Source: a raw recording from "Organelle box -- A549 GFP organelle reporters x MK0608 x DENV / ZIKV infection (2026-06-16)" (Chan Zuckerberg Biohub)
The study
Live human A549 lung adenocarcinoma cells carrying one GFP organelle marker and one mCherry virus reporter are filmed with or without dengue or Zika virus, and with the antiviral MK-0608 (blocks viral genome replication) or its solvent DMSO.

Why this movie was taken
It is one of 16 fields of the dengue plus MK-0608 (30 uM) arm; the comparison arms with this marker are dengue with DMSO, and uninfected with DMSO or MK-0608. It was not chosen for what it shows. Top left: GFP-SEC61B (endoplasmic reticulum). Top right: label-free phase, one plane. Bottom left: mCherry reporter pAL40 (dengue infection sensor). Bottom right: merge, GFP green, mCherry magenta. From general knowledge, not the record: such sensors are anchored in the endoplasmic reticulum and move into the nucleus once cut by the viral protease. Four frames, at 0, 6, 12 and 18 h; filming began a few hours after virus was added (exact delay and dose not given). 0.353 µm per pixel. GFP is a maximum projection that may not span the whole cell depth; gamma is 0.7, bright parts can saturate, and bleaching, drift and focus are uncorrected. Cells can move, divide or detach unseen between frames.

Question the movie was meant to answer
With MK-0608 present, do the sensor's location, the endoplasmic reticulum marker or the cells change over 18 h in a dengue-infected well, and if so, how?

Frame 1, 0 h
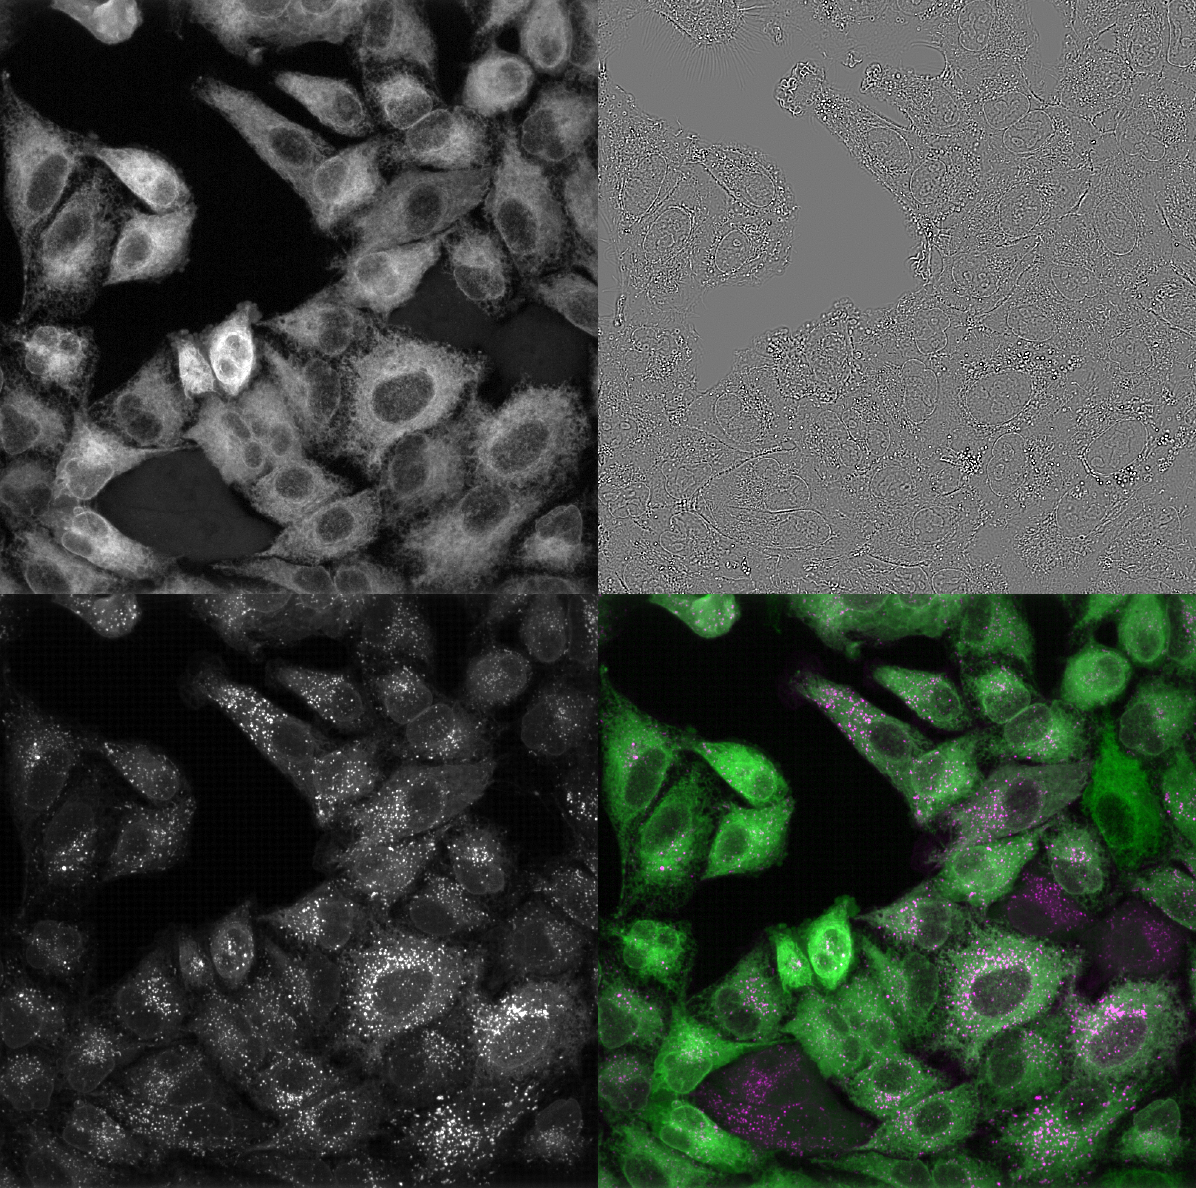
These A549 lung carcinoma cells carry GFP-SEC61B, a translocon subunit that marks the endoplasmic reticulum (ER), where flaviviruses translate their polyprotein and build replication sites. The mCherry sensor should be anchored in the same membrane until dengue's NS2B-NS3 protease cuts it, releasing a fragment into the nucleus. MK-0608, a nucleoside analogue, should stop the viral polymerase from copying genomes. Incoming RNA could still be translated, but probably yields too little protease for a strong signal. The test is whether the sensor stays out of the nuclei.

At this early point no cell shows clear sensor release. The sensor forms a faint cytoplasmic haze, with a rim around some nuclei as expected for ER, while nuclear interiors are mostly darker. Its brightest signal is in cytoplasmic puncta, often clustered beside the nucleus; these are probably lysosomes holding degradation-resistant mCherry, though sensor aggregates are possible. Cells almost lacking SEC61B also have puncta, so GFP bleed-through does not explain them.

The ER looks ordinary: a lacy network spreading from the nuclear envelope, with expression varying between cells. Most cells are flat and attached around a cell-free gap. Two small, compact cells at its edge have intense SEC61B, perhaps because they are thicker or stressed. Infection cannot be judged cell by cell yet.

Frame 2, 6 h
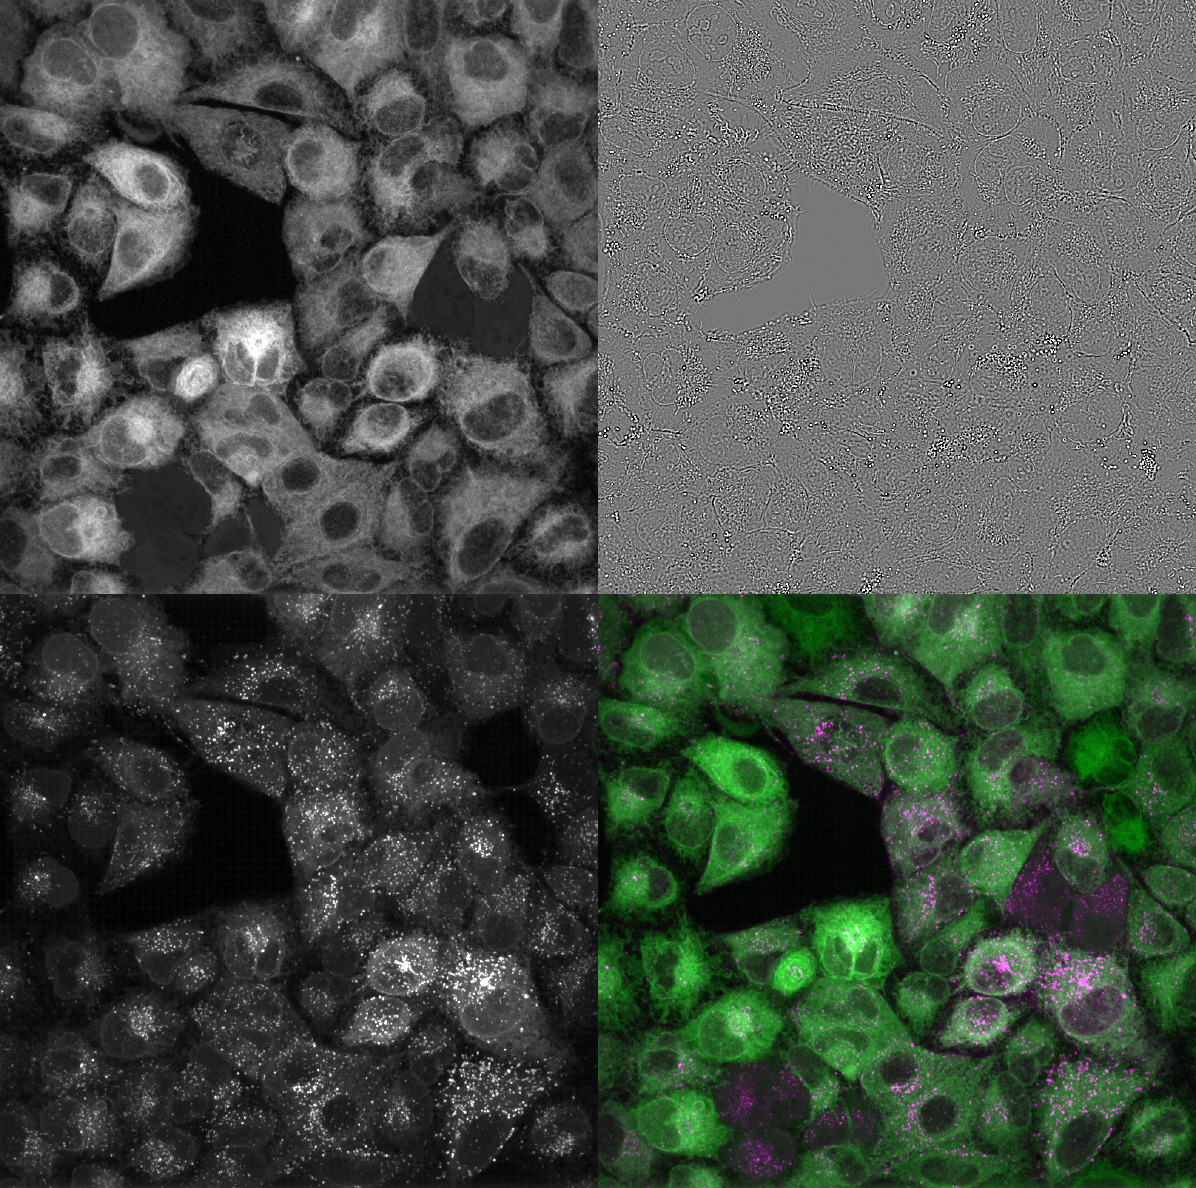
The monolayer keeps growing and closing its gap, with no convincing sign that dengue protease is releasing the sensor. Cells have spread and moved into much of the open space and are packed more tightly. The large, sensor-rich cell below the gap is replaced by two smaller ones with similarly strong sensor signal, probably daughters of an unseen division. Another cell at the gap's upper edge has lost its clear nuclear outline in SEC61B, possibly because it is in mitosis.

The sensor still marks cytoplasm, nuclear rims and puncta. A few nuclei carry faint haze, but it is no stronger than in nuclei of uninfected cells, and projected signal from above or below could contribute. Puncta gather tightly beside some nuclei, as lysosomes do near the microtubule-organising centre.

The ER remains a network without consistent reorganisation. One compact, SEC61B-bright cell has apparently spread out, arguing against terminal stress there. In two dengue fields given only DMSO, several nuclei are already evenly filled at this time, so infection is under way in that arm while this field lags. That fits MK-0608 holding replication back, although a different starting infection in this one well could also contribute.

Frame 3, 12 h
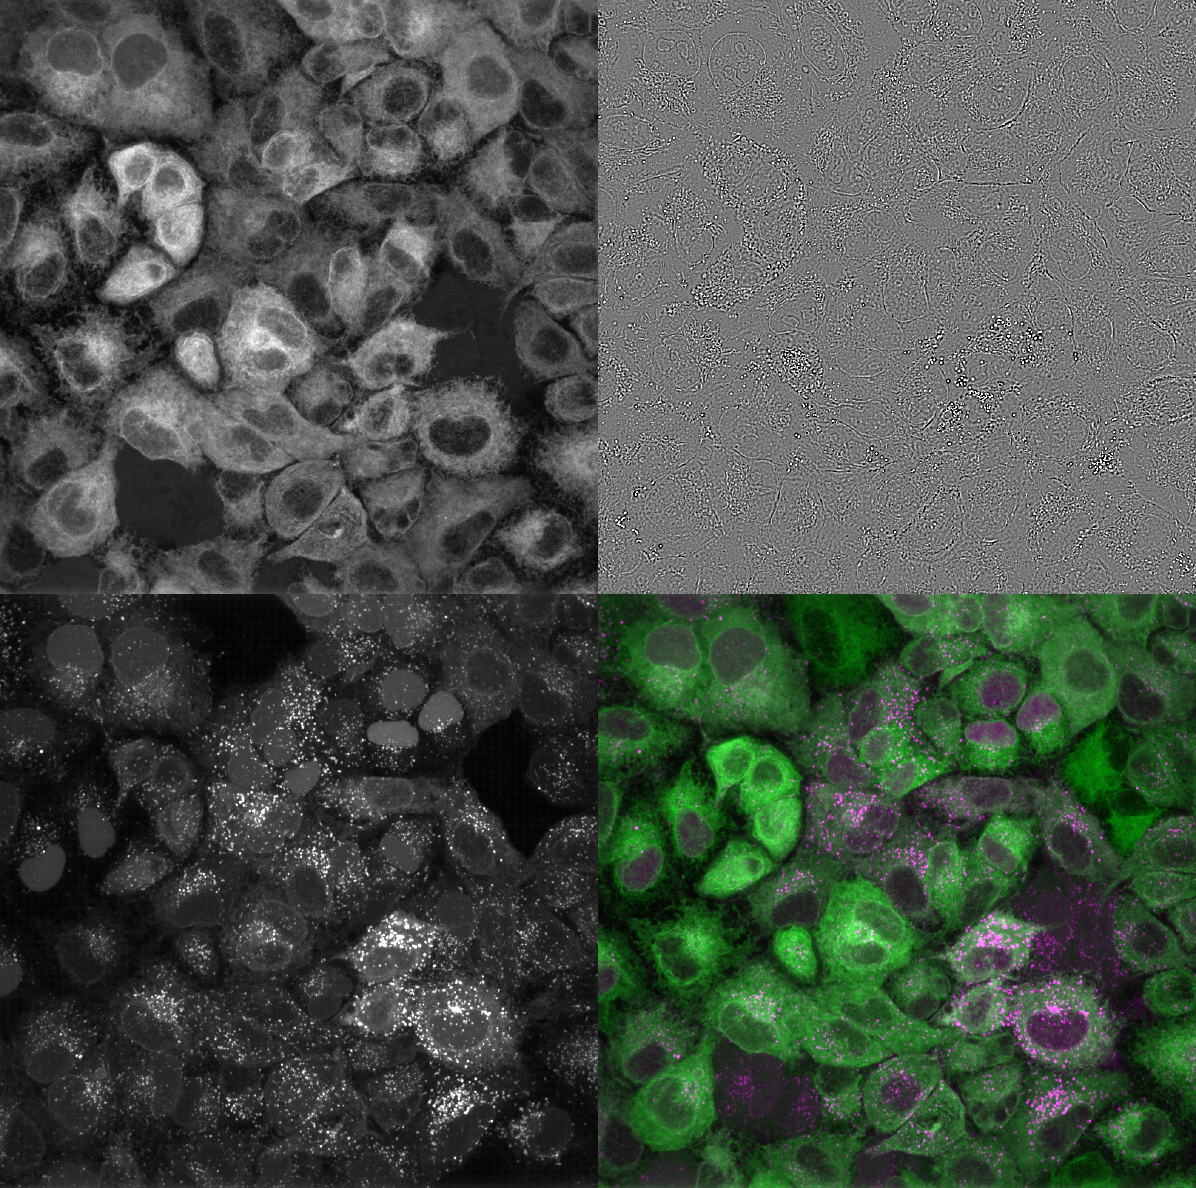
Dengue protease now appears to be active in a minority of cells despite MK-0608. In a cluster of three neighbours above the closed gap, and in two cells at its left, mCherry fills the nuclei evenly and is roughly two to five times brighter than the surrounding cytoplasm, as a cleaved, nucleus-targeted fragment should be. Several other nuclei are more weakly filled, while many stay dark with sensor only in rims and puncta. The 6 h reading of blocked replication is therefore weakened: the drug may be incomplete or slow to act, or translation of incoming genomes may yield enough protease. Spontaneous or drug-induced release is unlikely, because uninfected fields with DMSO or with MK-0608 show no such nuclei. The drug still appears to matter, since nearly every nucleus is filled by now in two dengue fields given DMSO.

The positive cells remain attached. Some have SEC61B concentrated on one side of the nucleus, but negative and uninfected cells show this too, so it is not evidence of ER remodelling. The DMSO dengue cells, by contrast, have compact, intense SEC61B patches.

Cells now cover nearly all of the central gap. At its left edge, two elongated SEC61B-bright cells are now four compact ones, probably after unseen divisions, so growth continues. They are not the small bright pair first seen at the lower edge.

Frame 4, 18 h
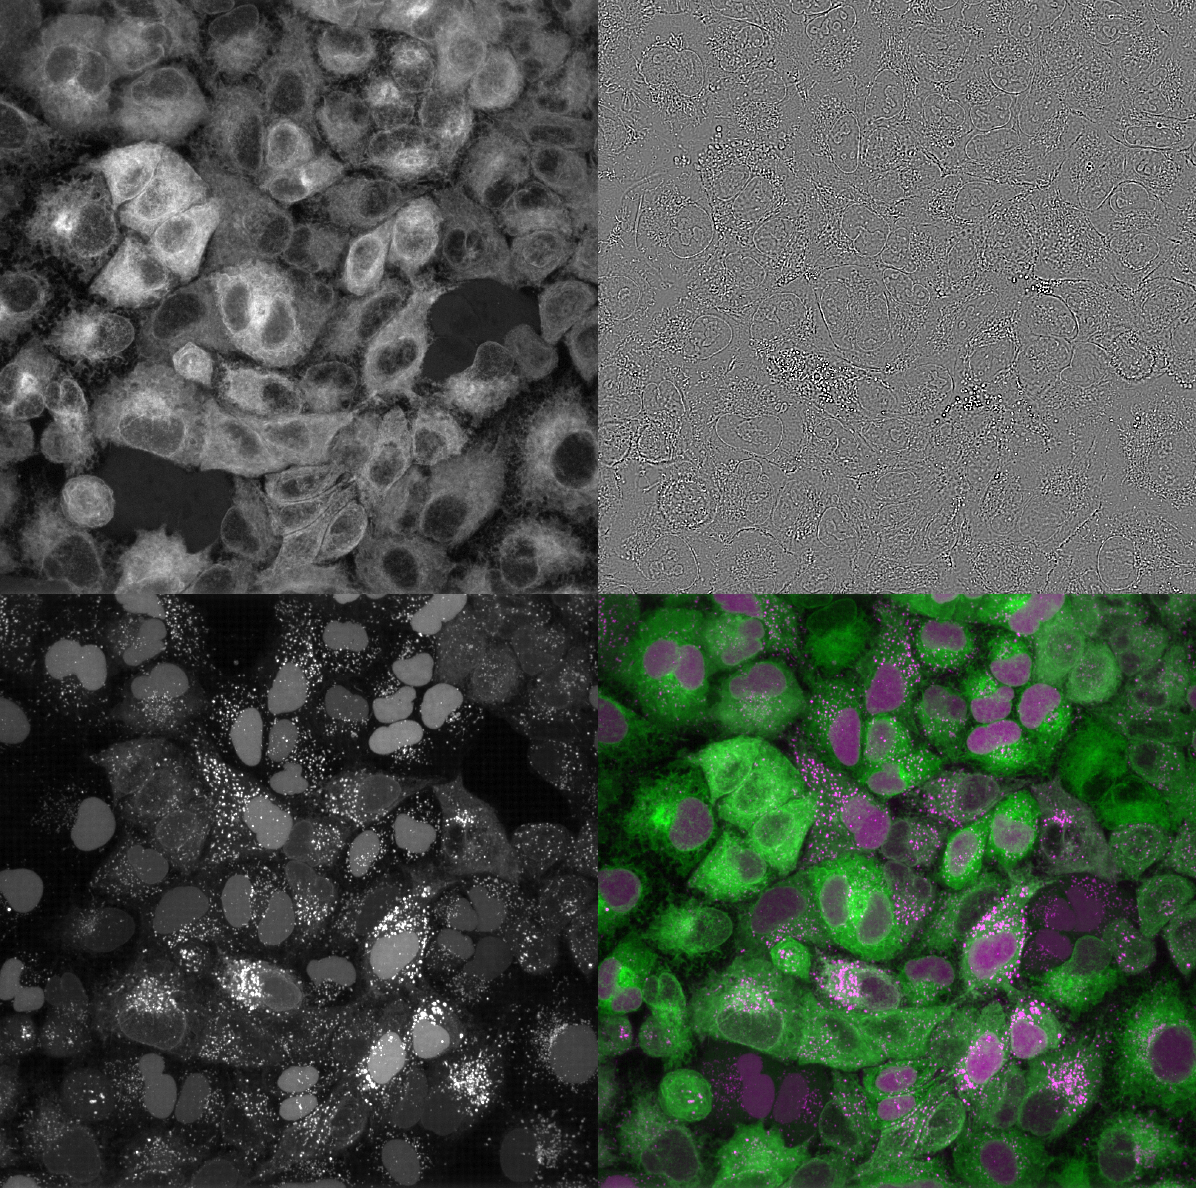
Sensor release has spread from a minority of cells to roughly half or more, so dengue protease is probably active widely despite MK-0608. Many nuclei are now evenly filled with mCherry, including several in the sensor-rich cells, while the surrounding haze and nuclear rims are faint, as expected if cleavage drains the ER-bound pool. Uninfected fields, with or without the drug, still show no filled nuclei, which supports the protease as the cause. Puncta persist, probably because lysosomal mCherry is beyond the protease's reach. Because cut sensor accumulates, modest protease made from residual replication or from incoming genomes alone could produce this slow rise. In two DMSO dengue fields nearly all cells are positive, so the drug arm still lags.

Several positive cells, notably the upper cluster and those at the left, have a brighter SEC61B patch beside the nucleus. This may be early ER remodelling, but such patches have not become more common across this field and are far weaker than the compact masses filling DMSO dengue cells. Three of the four SEC61B-bright cells keep sensor in the cytoplasm without clear release; the lowest now has a filled nucleus.

Most cells stay attached. About four have rounded up in phase, from mitosis or early detachment; the clearest has lost its nuclear outline, and its nucleus is not filled with sensor. SEC61B-dark patches contain sensor-labelled nuclei, so these are low-expressing cells, not gaps.

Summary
Dengue translates its polyprotein and replicates its genome on the ER. There its NS2B-NS3 protease can cut the ER-anchored sensor, freeing mCherry to enter the nucleus. MK-0608 should block genome copying and so keep protease scarce.

At 0 h the sensor marked cytoplasm, nuclear rims and puncta, and no nucleus was clearly filled. At 6 h this still held while cells spread into the gap. By 12 h a minority of cells, including a cluster of three, had evenly filled nuclei. By 18 h roughly half or more did, and their cytoplasmic haze and rims had faded, as expected if the ER-bound pool was cut. The puncta persisted, probably as mCherry in lysosomes, where its fluorescence is known to last (PMC3931630).

The ER remained a continuous network. By 18 h a few positive cells had a brighter SEC61B patch beside the nucleus, without a field-wide increase. The layer closed its gap by 12 h and mostly stayed attached at 18 h, with about four rounded cells.

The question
The sensor's location clearly changes: it is outside nuclei at 0 and 6 h, inside a minority at 12 h, and inside many at 18 h. One uninfected field with DMSO and one with MK-0608 show no filled nuclei through 18 h, so neither time nor drug alone releases the sensor; dengue protease is the likely cause.

Compared with two dengue fields given DMSO, release here is later and less complete. There, several nuclei are filled at 6 h and nearly all by 12 h. A second drug-treated field is also delayed, with two faintly filled nuclei at 6 h and many filled at 18 h. MK-0608 therefore probably slows infection without stopping it. Reported half-effective doses against flaviviruses including dengue are 5–15 µM (PMC4862633), so some replication at 30 µM is plausible.

The ER barely changes here. DMSO dengue cells gather SEC61B into compact, intense masses beside the nucleus by 12 h, resembling the replication compartments described for dengue and Zika (PMC10754076). This field shows only weaker, inconsistent patches, and one-sided ER also occurs in uninfected cells. Cells fill the gap and apparently divide, without widespread loss. These comparisons come from one well per arm, with few fields, so differences in dose or density between wells remain possible.

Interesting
1. Release is patchy. Three neighbours turn positive together by 12 h while others stay dark. They could be daughters of one infected cell, cells infected by neighbours, or chance. I am confident of the cluster, not its cause. Imaging every 15–30 minutes with lineage tracking, plus neutralising antibody after entry, would separate these.

2. Sensor release and ER gathering come apart under the drug. Many nuclei are filled by 18 h, yet few cells have the dense ER masses seen with DMSO. Remodelling may need more viral protein than sensor cutting does, or simply follow later; Zika compartments grow together with viral RNA (PMC10754076). Confidence is moderate for the difference, low for its cause. A longer film, with staining for NS3 and double-stranded RNA, would test it. The SEC61B-bright family does not show resistance: three of its four cells stay negative at 18 h, but one is positive.

3. Areas rich in sensor puncta tend to be more granular in phase, but the link is modest and appears equally in an uninfected field. It is therefore not an infection effect. Sensor-rich cells may accumulate lysosomes or autophagic vesicles, which is a guess. LAMP1 and lipid-droplet staining, and sensor-free cells, would test it.

